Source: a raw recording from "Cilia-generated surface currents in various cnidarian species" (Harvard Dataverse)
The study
The authors applied concentrated suspensions of fluorescent beads (63-75 µm or 1-5 µm) to live cnidarians of many groups, including corals, anemones, hydrozoans and jellyfish, and filmed them to trace any water movement along the body surface. There are usually three specimens or colonies per species, with no recorded treatments or controls.

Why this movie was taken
It is one recording of that survey: specimen #1 of the scyphozoan Cassiopea andromeda, with 1-5 µm beads. The stage is not recorded; it is probably the small polyp, not the medusa. It is a single-view, magnified colour video under red fluorescence lighting. Beads are bright dots, clumps or clouds, and discs when out of focus. Neither cilia nor tissue has a recorded label; orange tints depend on lighting. The round black border is the edge of the optics. The animal's orientation and the time of bead application are not recorded. About 0.88 µm/pixel (inferred); 300 frames, 0.0667 s apart, covering 18.0 to 38.0 s of a 161 s video, with one frame in two kept and dark margins cropped. Beads can also move by sinking, leftover flow or the animal's own movements, and can stick in mucus; whole-view shifts and focus or brightness changes can come from the camera or operator.

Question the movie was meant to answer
Do beads move along the animal's surface, and if so, where, in what direction and how fast?

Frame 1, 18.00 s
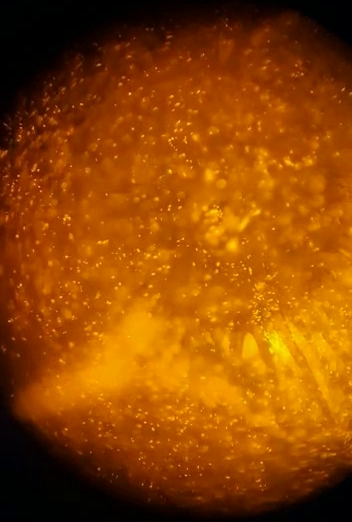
The animal is Cassiopea andromeda, probably a scyphistoma polyp: a soft cup on a stalk, with a ring of thin tentacles around an oral disc and a central mouth. Two thin epithelia enclose a jelly layer, the mesoglea. In polyps of the related scyphozoan Aurelia, the tentacle epithelium is ciliated (PMC4524682), and beating cilia could drive water and mucus along the surface. That can bring in food, clear debris and thin the stagnant layer that slows gas exchange, while muscle contraction moves tentacles and body more abruptly. The 1-5 µm beads test whether such a surface current exists here: ciliary transport should carry neighbouring beads steadily along the tissue, whereas sinking or leftover flow should ignore its contours.

At this moment the animal is surrounded by beads, sharp dots and blurred discs showing that they lie at several depths. On one side, dark bands alternate with pale, tapered wedges. In other specimens of this survey tentacles look like such bands, with lit water between them, so the bands are probably tentacles and the wedges the gaps. A dense bead group near the wedges' narrow ends may be held in mucus or gathered by flow. The broad hazy band next to them could be out-of-focus tissue or a bead cloud. One frame establishes neither flow nor its direction.

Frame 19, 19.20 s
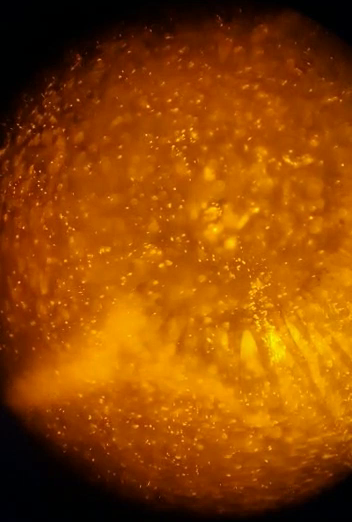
Water over the oral side is already moving beads toward the bright clump from several directions, which is what a surface current feeding one central place would do. Beads on opposite sides of the clump approach it, in each case at about 5-6 µm/s, while many neighbours stay almost still, perhaps stuck to tissue or mucus. A single leftover current would carry all sides the same way, so it cannot explain this; cilia could, although none are resolved.

The densest stream starts between the tentacles, where the bead group draws together into a narrower string reaching toward the clump. Converging flow could do this, as could a mucus strand pulling its beads along.

The hazy band slides outward past the tentacles at roughly 11 µm/s, faster than the beads, mostly keeping its form. It could be a drifting bead cloud or out-of-focus tissue. The dark bands and pale gaps nearly keep their places and shape over 1.2 s, so strong muscle contraction does not explain the rearrangement.

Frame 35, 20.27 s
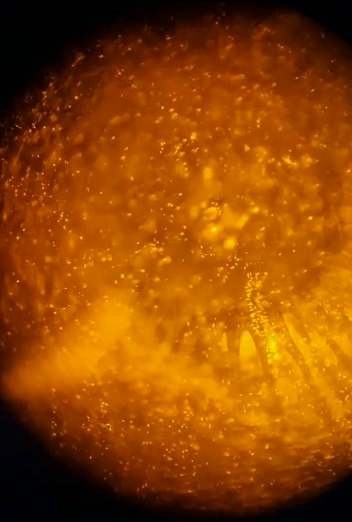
Water keeps drawing beads in toward the clump while the tissue and whatever clings to it stay nearly put. The bead string lines up along one tentacle gap, and its beads advance toward the clump at about 4-5 µm/s. Beads further out in the gap follow more slowly, at about 3 µm/s, so the string is fed from behind rather than swinging on a fixed end. That fits separate beads in a current, or soft mucus being drawn along, better than a tethered strand.

Beads on the other sides of the clump also approach it at about 5 µm/s, so the motion follows the radial plan of the animal instead of one shared drift. Ciliary beating is a good candidate, though unproven.

The hazy band slides about 11 µm away in roughly one second. Its inner margin becomes more uneven, with darker gaps showing through, which favours an out-of-focus bead cloud over tissue. The tentacles show no contraction.

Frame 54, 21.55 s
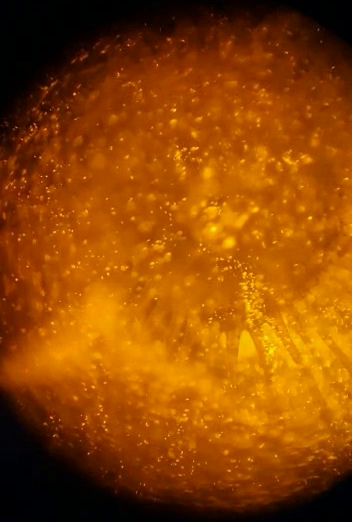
The inward current over the oral side persists, so it looks maintained rather than like the last push of a disturbance. The string's beads advance toward the clump at roughly 5 µm/s, and a few now trail from its leading end toward it. The string's outer part also looks looser, so the beads are not locked in a stiff strand; a current along the tentacle gap, or soft mucus drawn with it, both fit. Beads on the other sides of the clump keep approaching at about 5-6 µm/s.

The hazy band moves about 12 µm further from the tentacles in 1.3 s, roughly 9 µm/s. Its lower margin draws back, so sharp beads and faint oblique streaks show where it had been. The thinning, changing edge again favours an out-of-focus bead cloud over tissue; the streaks could be further tentacles or gaps of the same fan. The haze ignores the animal's radial plan, so it may be carried by a separate, higher layer of water. The tissue shows no contraction.

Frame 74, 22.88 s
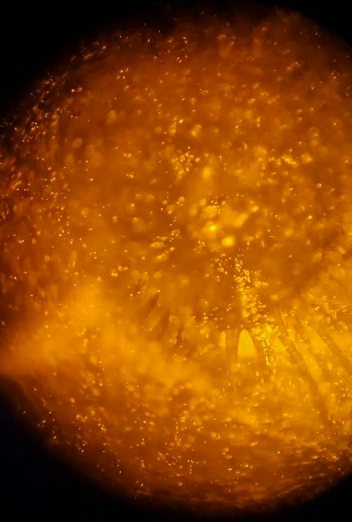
Water still converges on the clump from around it, and the animal's radial plan is now easier to see. The haze slides another 11 µm or so and thins, uncovering several dark, oblique streaks on its inner side. They keep their places as the haze leaves, so they are parts of the animal, either tentacles or spaces between them, which supports reading the haze as a bead cloud above it.

The new streaks slant opposite to the bands on the other side, and together they fan out around the bright clump. This suggests an oral disc, with the clump near its centre, perhaps on or near the mouth. Beads move inward across the disc at about 5 µm/s in the main stream and on other sides alike, so the current is directed toward the oral centre.

The string's leading beads bunch as they near the clump, as they would where incoming water slows. A steady, radial inflow fits ciliary transport better than leftover flow in one direction. The clump and the fan show no contraction.

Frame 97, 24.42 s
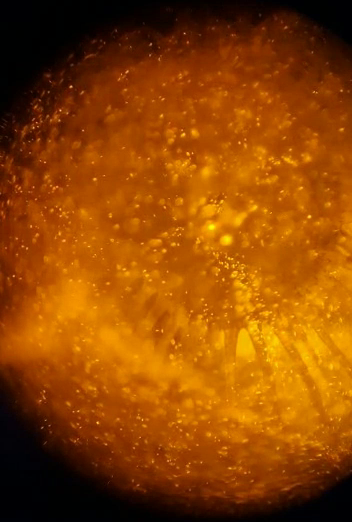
Water now clearly moves in different directions over different parts of the animal. Over the disc it runs inward: the string's leading beads advance roughly 10 µm in 1.5 s, a few of the fastest about 15 µm, and spread into a looser fan, while beads on the clump's other sides keep approaching it. Among the newly exposed dark streaks, by contrast, a few beads creep about 13-14 µm outward, away from the clump, while the streaks hold their places.

The string's loosening weakens the idea of one tethered mucus strand and fits beads carried separately, or in soft, spreading mucus.

The haze drifts about 13 µm further out, near 9 µm/s and a little slower than before, and beads beyond the tentacle bases on that side also head outward. Inflow over the disc and outflow between or over the tentacles could be two limbs of one circulation driven by cilia, but the beads' heights are unknown, so two independent water layers remain possible. The clump and fan show no contraction.

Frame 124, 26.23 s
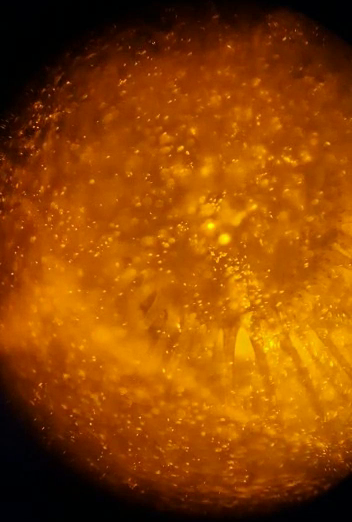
The oral inflow carries on at the same pace, and it comes from many sides rather than two. Bead groups on the clump's other flank, away from the string, move about 9 µm toward it in 1.8 s, opposite to the haze, and beads on further sides approach at about 5 µm/s. The string's inner beads also edge closer and stay spread out. Such convergence on a possible mouth fits ciliary transport; because water cannot pile up there, it must rise, sink or enter the animal near the centre, which this view cannot show.

The haze's outer part drifts roughly 13 µm away, while the part nearer the tentacles shifts only about 4 µm, so the cloud is being sheared and thinned. Among the dark streaks, a few beads again slip outward by 11-15 µm.

The streaks keep nearly the same places but gain sharp edges and pale strips between them as the haze clears, supporting a continuous fan of tentacles and gaps around the disc. No contraction is visible.

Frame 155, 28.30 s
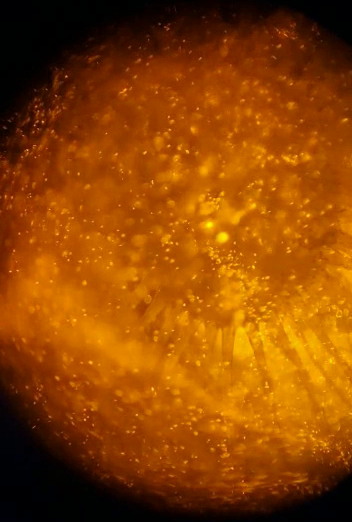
Water is still carrying beads inward over the disc from all sides toward the possible mouth. Beads in the main stream move at about 6 µm/s, fastest while crossing the open disc and slower close to the clump, where they spread into a broad fan; bright beads packed between two tentacles behind them thin out. Slowing and dividing of the water near its meeting point would explain the fan. Separate beads in a current, or in soft mucus, would do this better than one taut strand.

On the clump's other flank, most moving beads keep approaching at about 5 µm/s. Further out, among the dark streaks, a few sharp beads instead slip 10-20 µm outward past blurred ones that hardly move, so inflow and outflow lie side by side and probably at different depths.

The haze's outer part drifts about 14 µm, slower than at first, while its inner part advances 4-5 µm. The dark streaks and tentacles nearly keep their places as beads cross them, so no contraction is visible.

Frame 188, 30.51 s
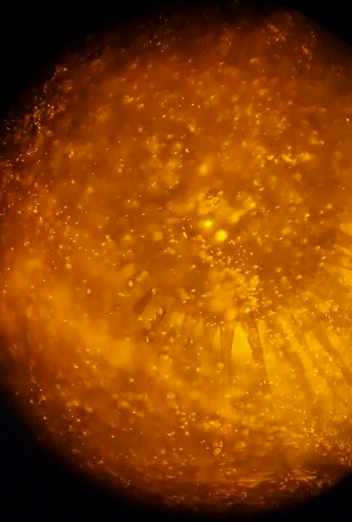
Water still flows inward over a quiet animal, while beads among the dark streaks increasingly go the other way. In the main stream beads approach at about 7 µm/s, and those on other sides at about 5 µm/s, no slower than before. A leftover current should have weakened by now, so something probably keeps driving it; cilia are the obvious candidate.

Among the dark streaks, several sharp beads slip outward by about 10-18 µm in 2.2 s, while blurred beads nearby hardly move. The haze's outer part creeps about 12 µm as it reaches the edge of the view, and its inner arm still moves about 8 µm outward, so outflow on that side continues.

Beside the clump, the bead fan opens wider and thins, and the clump gains no obvious beads. Flow dividing, rising or sinking near the centre fits this better than large-scale capture at a mouth.

The dark streaks look crisper as haze thins or focus shifts slightly. The tentacles show no contraction.

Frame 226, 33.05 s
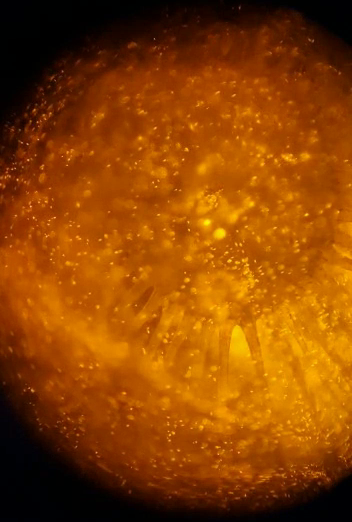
Water is still being drawn off the tentacle bases toward the central clump, and over the rest of the disc it also keeps moving inward at about 5 µm/s. The beads bunched there at 30.51 s loosen into a column and advance roughly 20 µm, while the finer beads of the earlier fan are no longer distinct ahead of them. One batch following another at an unchanged pace suggests a sustained current, as cilia could maintain. The clump again gains no obvious beads, so the water probably turns aside, rises or sinks before reaching it, and capture at a mouth remains unsupported.

Beside the dark streaks, the outward movement strengthens: several sharp beads travel 15-20 µm or more away from the disc, at about 5 µm/s. The haze's inner arm keeps moving outward too, at about 3 µm/s, so this flank has a steady outflow.

The clearing exposes rounded inner ends on a dark streak and on the bright wedge. These are probably notches between neighbouring tentacle bases at the oral disc's rim, dark or bright according to what lies behind. The animal shows no contraction, only a drift of a few micrometres.

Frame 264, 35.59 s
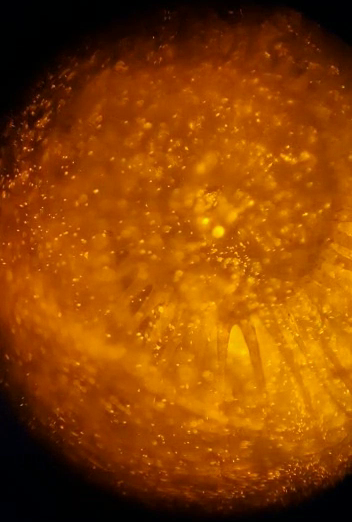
Water is still flowing off the tentacle bases toward the centre, then slowing before the clump. The bead column advances roughly 15-20 µm in 2.5 s, loosens and spreads into a band across the clump's near side, while the stretch behind it thins out. Beads on the disc's other sides also keep approaching, at about 4-6 µm/s. The clump gains no obvious beads, which again argues against capture at a mouth. Cilia on the oral disc could maintain this inflow, but none are resolved.

On the flank with the dark streaks, about half of the beads near them now slip outward, typically 10-20 µm, following the tissue's contour, and some linger at the rounded inner ends. The haze's inner arm moves outward as well, at about 3 µm/s, so an outward current between and over the tentacle bases is likely, though its height is unknown and sinking into the gaps could contribute.

The curved boundary from which the tentacles fan stands out more clearly, strengthening the reading of an oral disc rim. The tentacles show no contraction; the clump and gaps shift only a few micrometres.

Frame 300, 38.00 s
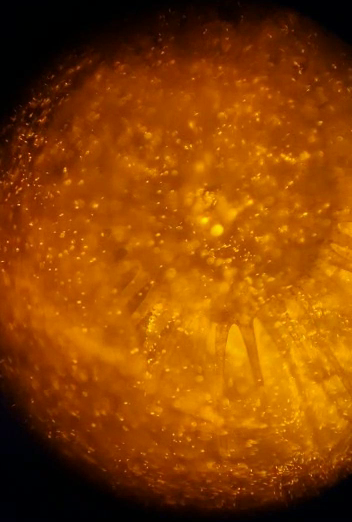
Water keeps easing inward over the disc, but beside the clump the main stream is spreading out. The bead band's leading part advances only about 10 µm in 2.4 s, opens into a loose arc and loses sharp beads, with mainly blurred ones behind it, although beads further back still move at about 6 µm/s. Slowing close to the clump fits water that turns, rises or sinks there better than capture at a mouth, although beads leaving focus would also thin the band.

On the flank with the dark streaks, sharp beads collect into a short chain and a bright patch at a tentacle's base, while others further out slip roughly 15 µm or more outward along the tissue. Gathering and slippage side by side suggest that some beads are held back by mucus or tissue while water passes.

The haze's inner arm still moves outward at about 3 µm/s, and the tentacles show no contraction. Inflow from many sides of the disc, next to steady outflow on one flank, cannot be one shared drift. It has persisted for 20 s, so ciliary driving is likely, but it is unproven because cilia and bead depths are unresolved.

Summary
The animal is probably a small *Cassiopea* polyp seen onto its oral disc. Thin tentacles fan from the disc's rim; the tapered wedges and rounded dark slits are probably gaps between their bases, and the central clump may be the mouth region. Clump and disc drift slowly, up to about 20 µm in 20 s, with no visible contraction; some stuck beads move less, so this is not simply a camera shift.

Throughout 18-38 s, beads move inward over the disc from many sides and converge on the clump. The densest stream starts between tentacle bases: beads gather into a string (18-21.6 s), loosen and advance (24-28 s), and a second batch follows (30.5-35.6 s) and spreads into an arc by 38 s. No obvious capture occurs. On one flank, more and more beads slip outward past tentacle bases, clearest from 30.5 s. The haze there, probably an out-of-focus bead cloud, drifts outward: its outer part slows from about 11 to 6 µm/s while leaving the view, and its inner arm continues at about 3 µm/s.

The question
Largely answered. Beads do move over the animal. Over the disc, about four in ten tracked bead paths run inward and only about one in twenty outward, the rest staying nearly still. Inward beads travel at about 5-6 µm/s relative to the clump, the fastest at 10-12 µm/s, without slowing over 20 s. The main stream is fastest, about 7 µm/s, some 65-80 µm from the clump's centre and slows to about 4 µm/s near it. On the flank with the dark slits, beads leave at about 3-6 µm/s. A shared drift or single leftover current cannot make opposite sides converge. Ciliary driving is therefore likely, and in black corals cilia carry particles toward the mouth and out along the tentacles (PMC13319206). It remains unproven: no cilia or bead heights are resolved, and slow rising or sinking of water over the animal could also draw beads together.

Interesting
1. The disc carries beads inward while a neighbouring sector between tentacle bases carries them outward. This could separate feeding from cleaning routes, or be the return limb of one circulation at another height. Confidence is high for the two directions and low for their function. Depth-resolved bead tracking, with cilia imaged and then reversibly stopped, would test it.

2. Converging beads do not visibly pile up: the clump's brightness stays level while they keep arriving, and many drop out of view before its centre. Water must leave by rising, sinking or entering the mouth. Confidence is moderate that most beads are not retained in view, low for the exit route. A side view, or beads later sought in the gut, would decide.

3. Two round bright bodies within the clump, the larger already faint at 18 s and both distinct by about 22.9 s, keep their places beside each other to 38.00 s while nearby beads pass. They might be trapped bead aggregates or autofluorescent cells, perhaps containing algal symbionts, which *Cassiopea* polyps can host (PMC10808518); sharper focus may have revealed them. Confidence in their identity is very low. Imaging before bead addition, with separate chlorophyll and bead channels, would decide.

